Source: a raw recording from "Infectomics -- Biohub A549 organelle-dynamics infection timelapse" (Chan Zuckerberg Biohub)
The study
Live A549 human lung adenocarcinoma cells carrying a fluorescent organelle reporter are filmed over time on Mantis, a combined label-free and light-sheet fluorescence microscope, to follow organelles with and without viral infection. With this marker, the record lists uninfected control (wells B1, B4) and dengue virus at MOI 5 (wells B2, C4), 12 fields each.

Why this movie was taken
It is one uninfected control field from well B1 (no virus or vehicle added), for comparison with the infected wells. It was not chosen for what it shows and may be uneventful. Top: green = SEC61B (endoplasmic reticulum). A viral sensor (magenta) is listed, but this well has only background there, so its cells appear to lack it. Bottom: label-free phase of the same field, one plane. 50 frames, 26.6 min apart, from 3.5 to 25.24 h after the plate's other wells were infected (taking the archive's time as the first frame); 0.182 µm per pixel. The fluorescence is a projection that may not span the cells' whole depth, reduced in size, with gamma 0.7 and fixed contrast; the brightest parts can saturate. No bleaching, drift or focus correction was added. Other fields of this well may overlap it.

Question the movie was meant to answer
How do the endoplasmic reticulum signal, cell shape and cell behaviour look over about 22 h without virus, and what, if anything, changes?

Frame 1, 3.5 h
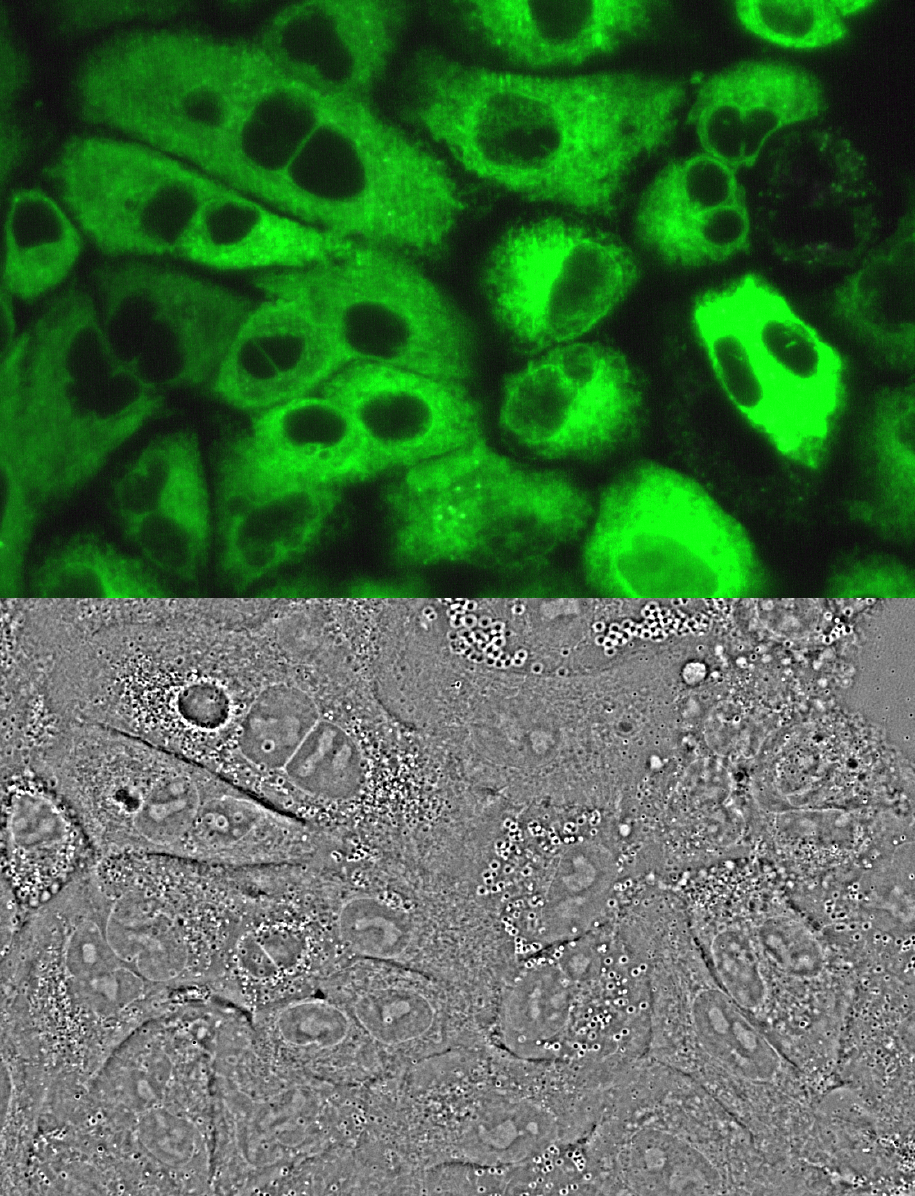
These A549 cells, derived from human alveolar epithelium, form a nearly closed sheet in which each cell's endoplasmic reticulum (ER) is labelled by SEC61B, a subunit of the membrane channel that admits newly made proteins. The ER is one continuous membrane system that includes the nuclear envelope, so the reporter fills the cytoplasm, rims the nuclei and leaves their interiors dark. Dengue virus is known to remodel this membrane for replication; this uninfected field shows what the ER does on its own.

The cells look spread and interphase, with clear nucleoli in phase and no obvious mitotic figure. Many have two nuclei or lobed ones, probably from earlier failed divisions, though fusion is possible. Where paired nuclei abut, a thin SEC61B line marks envelope or ER squeezed between them. Reporter level varies widely, from a saturated binucleate cell to neighbours almost without signal, most likely reflecting unequal expression rather than different amounts of ER. In two central cells the ER is densest beside the nucleus and thins into a lacy periphery. Phase shows crowded refractile vesicles there, perhaps lipid droplets or lamellar body-like organelles; in the lower cell they overlap the dense ER. That cell also carries a small ER-rimmed compartment against its nucleus with a nucleolus-like body inside, so it is probably a nuclear lobe or a second, small nucleus. One large cell holds a vacuole, nearly 9 µm wide, that excludes ER. Uneven ER, lobed nuclei and vacuolation therefore exist here without virus.

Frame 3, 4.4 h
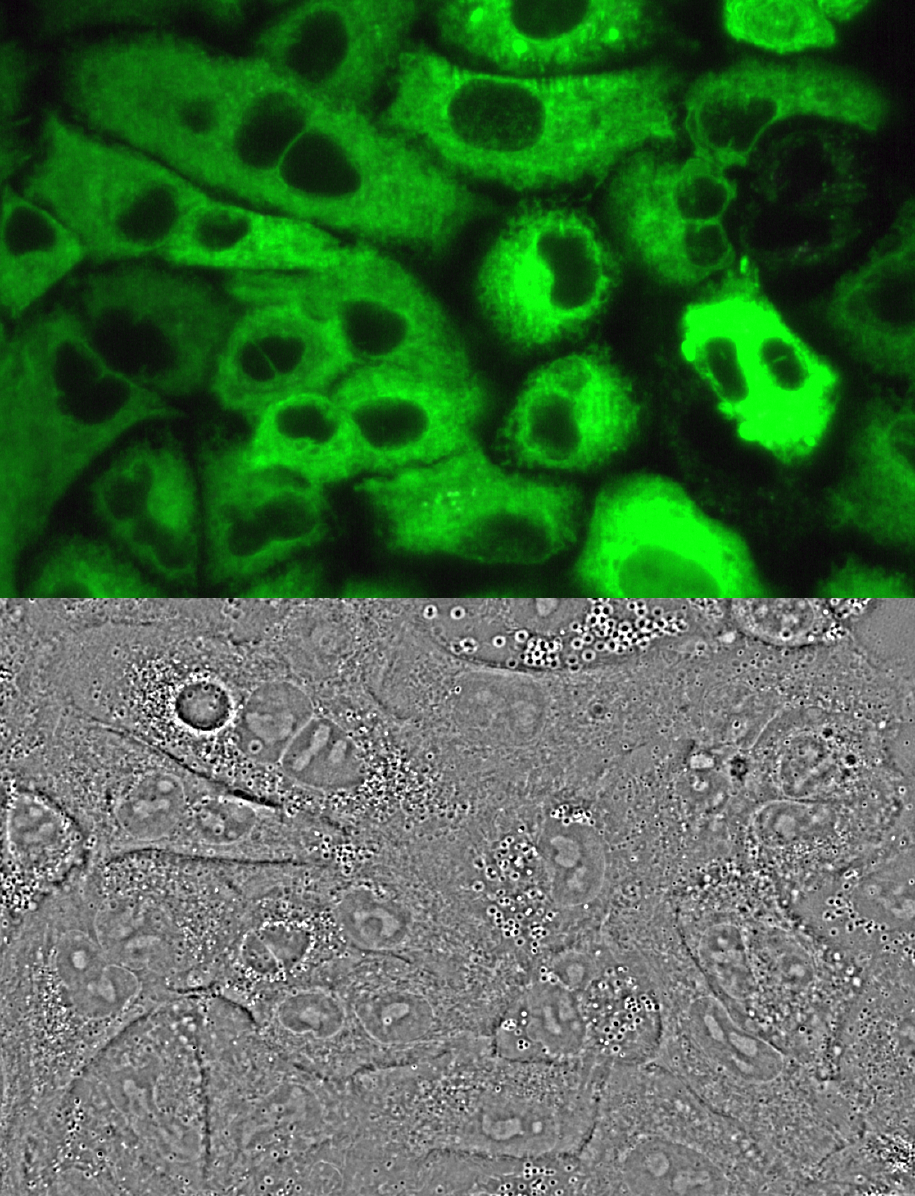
The sheet stays interphase, with no visible division or death, while its cells remodel their shape and nuclei. Beside the weakly labelled cell near the bare patch, one cell stretches around that neighbour toward the open space. The apparently binucleate cell below it spreads and dims, most simply because its ER is now in a thinner layer, though a focal shift could contribute.

In the upper central cell, the nucleus goes from a teardrop to a kidney shape, its hollow facing the dense ER. Vesicles crowd that same side, so packed organelles may press on it, perhaps with cytoskeletal forces. In the cell below, the small compartment beside the nucleus still holds its nucleolus-like body, which favours a nuclear lobe or small second nucleus over a vacuole.

The brightest cell's smooth edge becomes lobed, and a knob at its tip at 3.9 h is slimmer by 4.4 h, suggesting active protrusion or retraction. SEC61B lines persist inside its nuclei, clearer in one than in the other, probably as nuclear-envelope folds. The large vacuole also persists.

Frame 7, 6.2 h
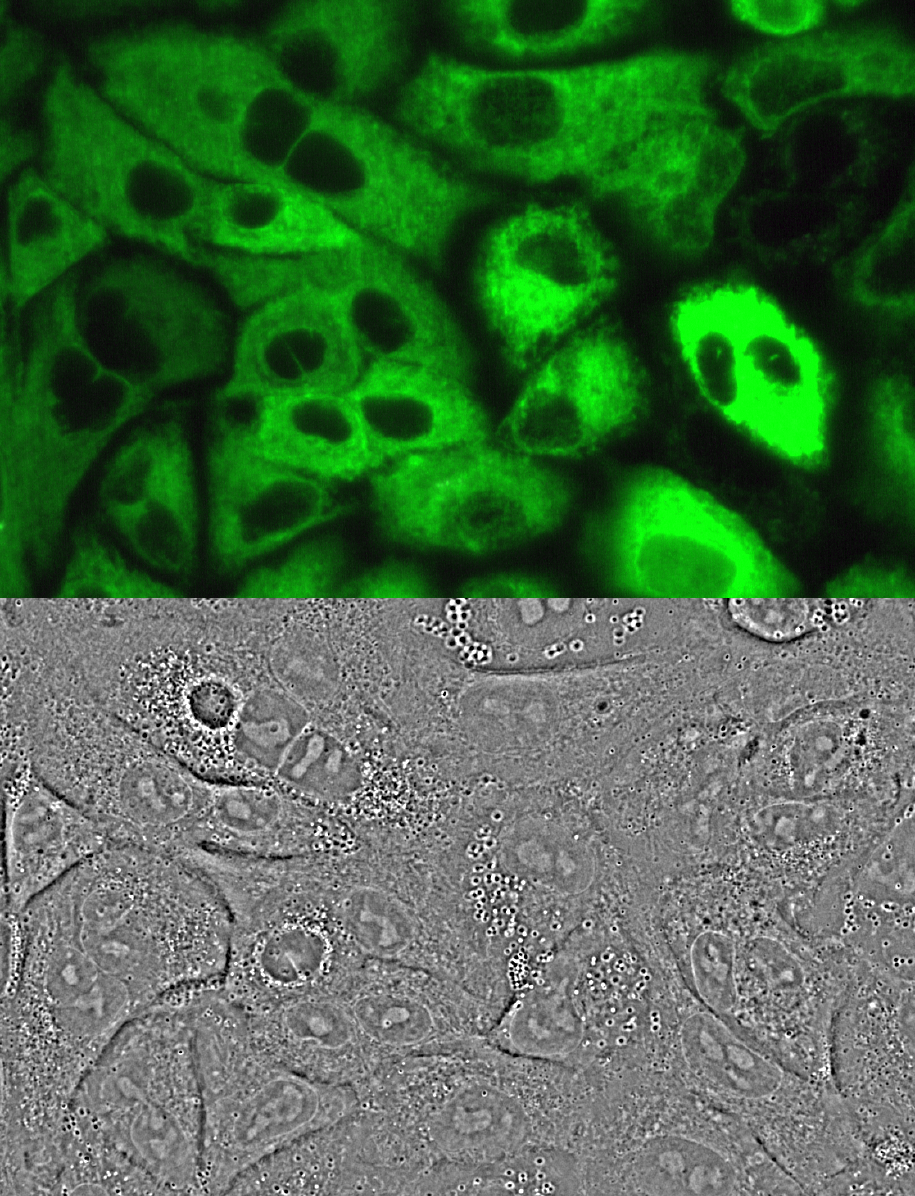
The upper central cell polarises: its round outline becomes a teardrop by 5.3–5.7 h, and by 6.2 h its tail reaches the cell below. Its dense ER swings from beside the nucleus to the tail side, and its vesicles string out the same way, probably because microtubules and actomyosin reorganise both together. The flattened side of the nucleus keeps facing the dense ER as it turns, which fits local crowding or cytoskeletal pressure but does not prove it. The lower cell also narrows to a point, away from its own dense ER.

The brightest cell loses its large lobes and becomes a smoother oval, so that ruffled edge was a passing phase. Its intranuclear SEC61B lines persist.

The apparently binucleate cell beside the weakly labelled one keeps spreading. By 5.3 h its two round nuclear profiles are joined in a single hourglass outline, so it probably has one deeply lobed nucleus rather than two. SEC61B signal then veils it, suggesting thin ER above or below. Several other flat cells veil too, so a focal shift probably contributes. No division or death is visible.

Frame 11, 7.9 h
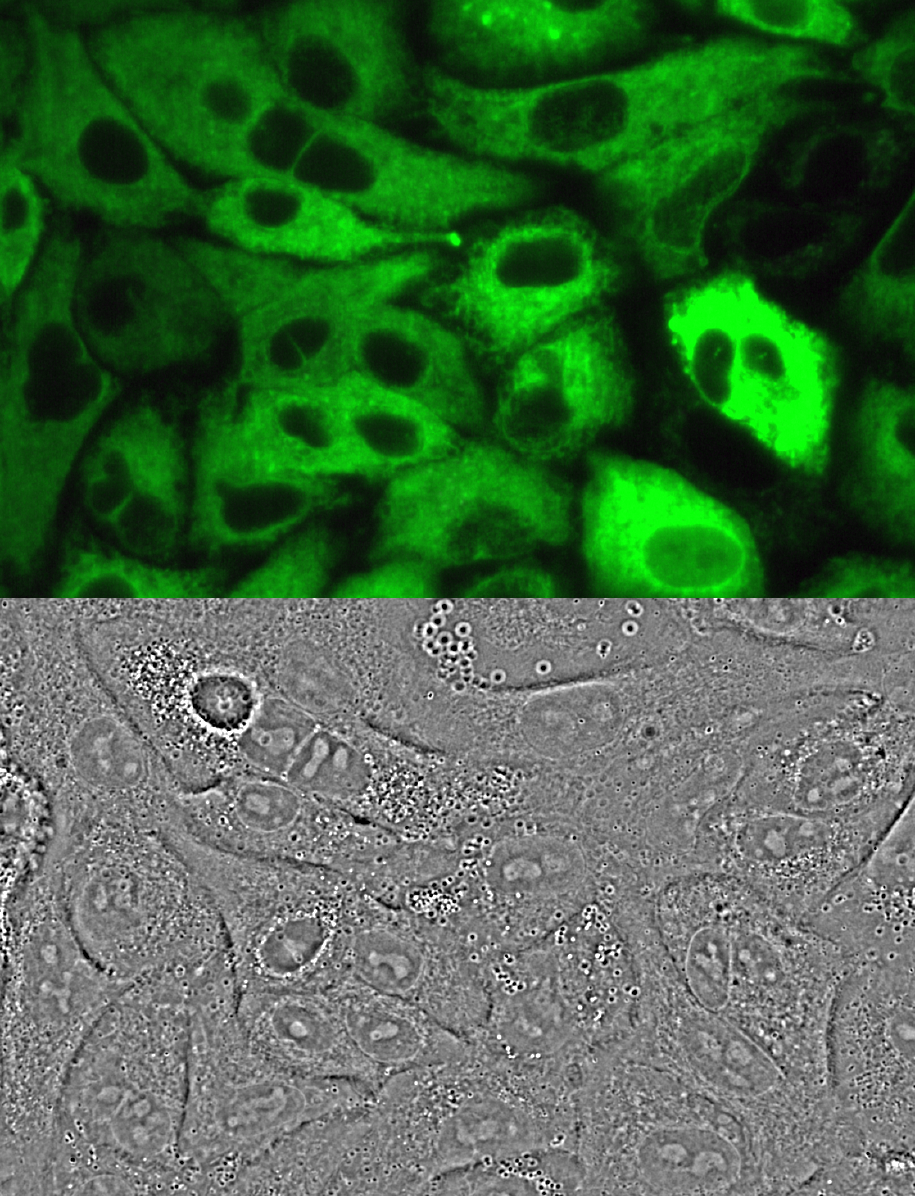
The upper central cell gives up its polarity: its ER-rich tail still points at the lower cell at 6.6–7.0 h, but by 7.9 h the cell has broadened, its ER encircles the nucleus and a lacy fringe spreads from its edge. Its nucleus widens into an oval with its long side toward the thickest ER, suggesting that cytoskeletal tension on it has been redistributed. The lower cell also blunts its point, and strands of ER fan through its cytoplasm, probably along microtubules.

The slender cell beside the vacuolated binucleate cell now elongates toward the upper central cell. Its thin ER-containing process is clear by 7.5 h and ends in a bright knob at 7.9 h. Extension is the likeliest reading, although a trailing fiber could look similar.

The brightest cell becomes ragged again, so its edge alternates between smooth and protrusive rather than ruffling once. The triangular cell at the left border contracts and partly leaves view. No division or death is visible.

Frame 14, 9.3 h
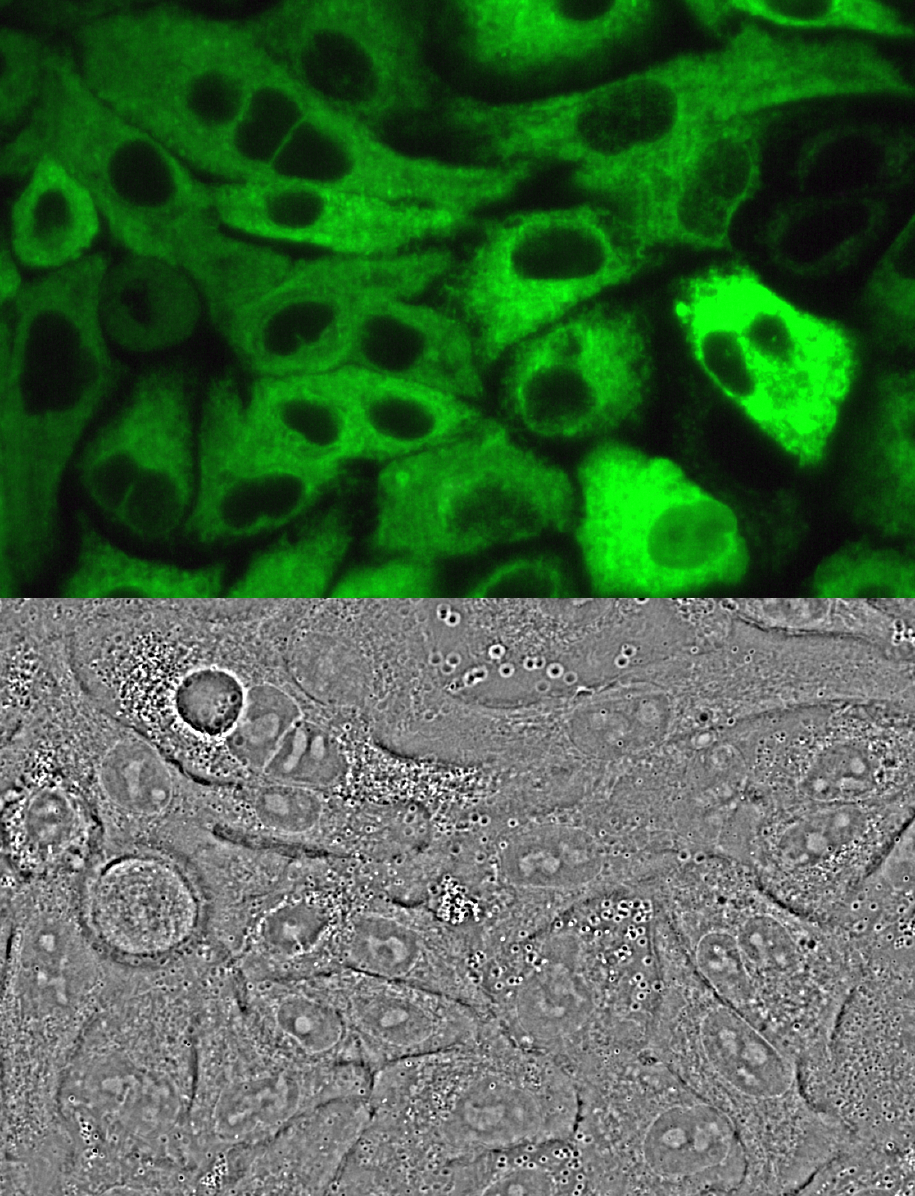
A weakly labelled cell near the left border appears to be entering mitosis, the first candidate in this field. It is spread with clear nucleoli at 7.9 h, pulls in its edges by 8.4 h, is a sphere by 8.8 h and stays round at 9.3 h. The interphase nucleus and nucleoli are no longer distinct in phase, and SEC61B surrounds a small, irregular dark centre, as expected if ER is excluded from condensed chromosomes or a spindle. In other cells, such rounding comes from adhesion loss, cortical actomyosin tension and osmotic pressure. No chromosome plate or separation is visible, so detachment or early death remains possible, though the cell does not bleb.

The large vacuole swells from about 10 µm across at 7.9 h to nearly 12 µm at 9.3 h, and its ER-free space widens with it, probably by taking in fluid or fusing with other vesicles.

The slender cell's process loses its knob by 8.4 h, then widens as ER-containing cytoplasm fills it, supporting extension. The left-border triangular cell returns to view as a compact oval. By 9.3 h, the bright lower cell grows lobes and its nucleus indents, suggesting local contraction.

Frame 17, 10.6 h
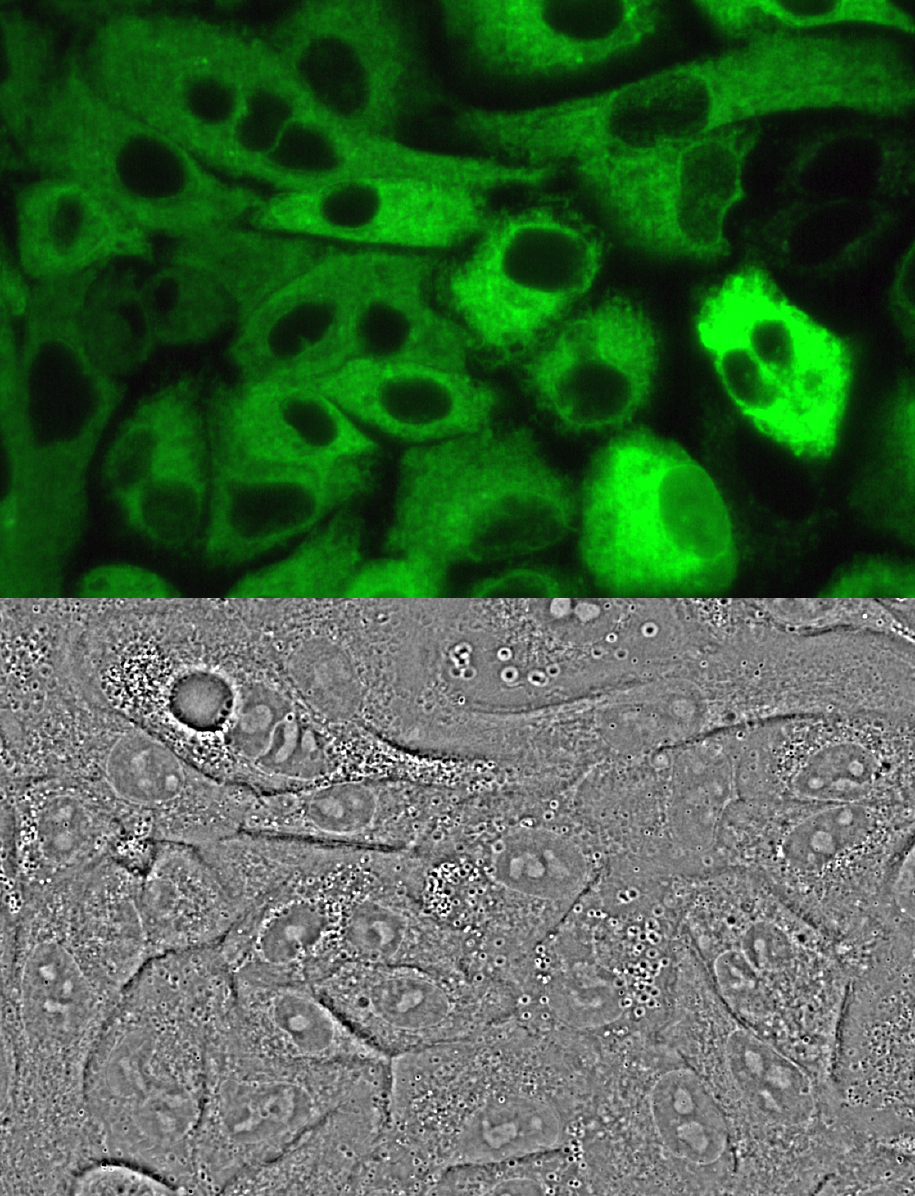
The weakly labelled rounded cell completes mitosis, settling the question left open at 9.3 h. By 9.7 h two round daughters lie side by side, so chromosome separation and furrowing fell largely within one 27-min interval. In dividing cells generally, an actomyosin ring pinches the cell while ER is shared between both halves; here both daughters carry dim SEC61B signal. They flatten by 10.2 h and are respread by 10.6 h, each with a compact, irregular ER-free space bounded by SEC61B, as expected while nuclear envelopes re-form and adhesions return.

The neighbouring oval cell also respreads, but keeps its single nucleus, so its rounding was probably a reversible contraction. At the lower border another cell domes up at 10.2–10.6 h, but too little of it is in view to call mitosis.

Below the centre, two nuclei that seemed to share one ER-filled body become separated by a clear boundary from 10.2 h, so some apparent binucleate cells are probably tightly apposed neighbours.

The bright lower cell loses its lobes and its nucleus smooths, consistent with relaxed contraction. The upper central cell becomes more compact, with a tubular ER fringe around it.

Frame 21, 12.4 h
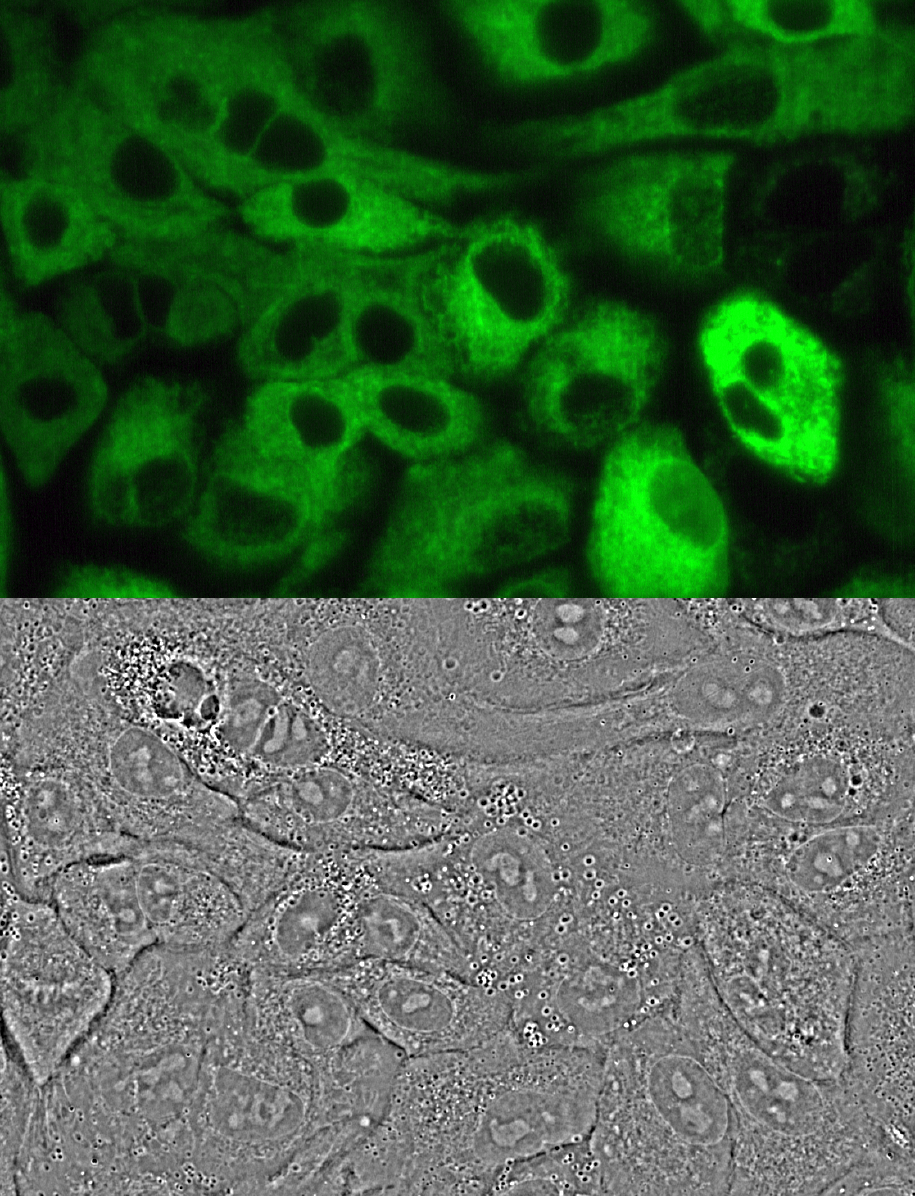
A second cell enters mitosis: the large cell at the left border still has a nucleus and nucleoli through 11.5 h, then by 12.4 h has drawn into a diamond with a narrow row of aligned structures in phase where the nucleus lay. This is most likely a metaphase plate, its chromosomes held by opposing spindle pulls. SEC61B is excluded from an irregular central area, as expected when ER is kept out of the spindle.

The vacuole, still a smooth sphere more than 11 µm wide at 11.5 h and slightly uneven at 11.9 h, crumples by 12.4 h, and SEC61B signal veils its space. It probably collapsed or fragmented, although a focal shift may add to the veil.

The earlier daughters lie close together, with a thin SEC61B line between their nuclei; sisters can thus mimic a binucleate cell, though furrow regression is not excluded.

In the lower central cell, the small compartment beside the nucleus, present since 3.5 h, is plainest at 11.0–11.5 h as a round ER-free bud joined to it, then loses contrast. A persistent nuclear lobe moving through the optical section explains this better than a new bulge or vacuole. Clustered vesicles there and in its upper neighbour disperse, probably by cytoskeletal transport.

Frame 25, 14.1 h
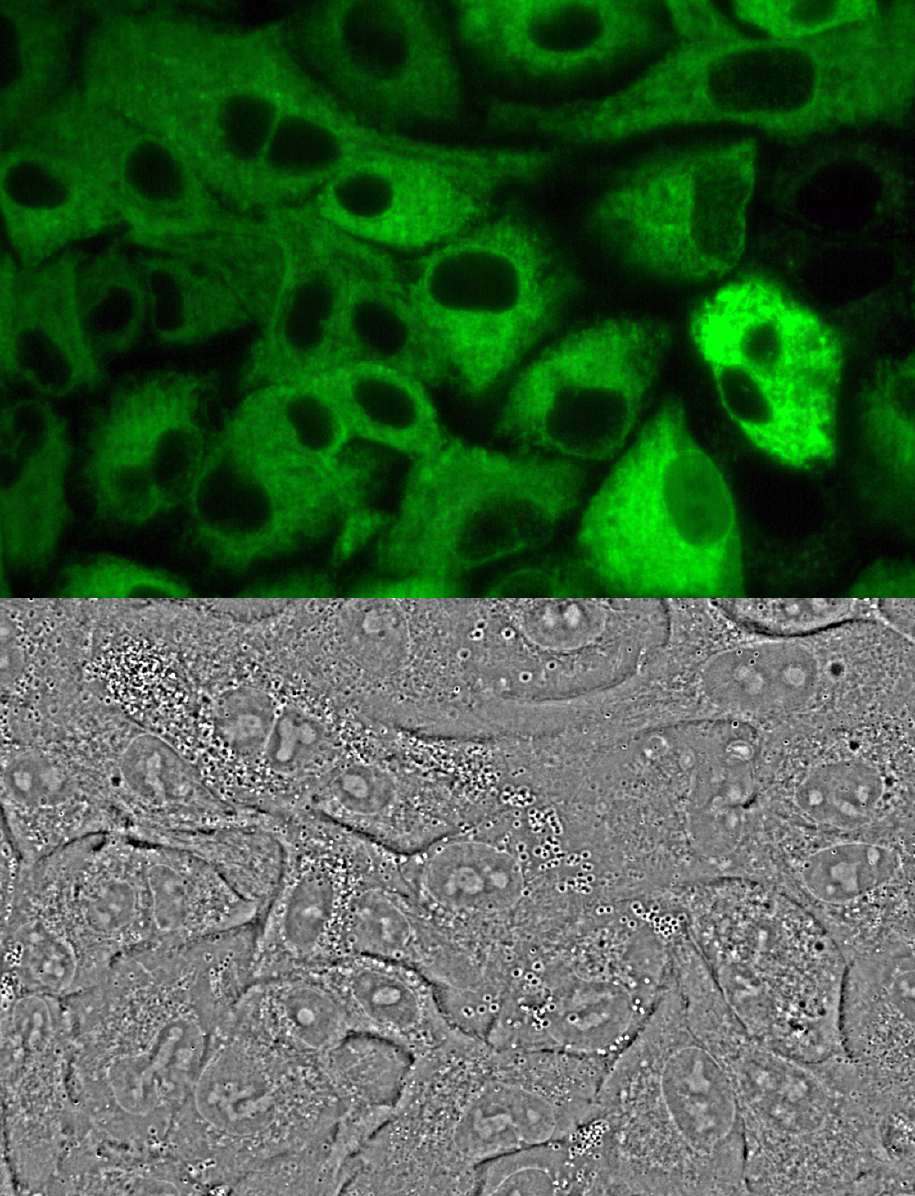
The large cell at the left border completes division, supporting the metaphase reading. The single row of chromosomes is gone by 12.8 h, replaced by two bodies lying along the expected spindle axis, so anaphase and most of cytokinesis fit within about 27 min. By 13.7–14.1 h both daughters are spread, with distinct nuclei and nucleoli and ER-filled cytoplasm, as expected once the envelope re-forms from ER membrane.

The vacuole is gone by 12.8 h and does not return. Crowded small vesicles and ER occupy its place, favouring real collapse or fragmentation over a focal shift; fluid loss or fusion with the cell surface could have emptied it.

The upper central cell repolarises: its lacy fringe retracts, its nucleus turns sideways, and its dense ER gathers into a point. The flattened side of its nucleus again faces that ER. The lower central cell narrows into a leaf shape and the bright lower cell sharpens its tip, probably through renewed actomyosin contraction and protrusion.

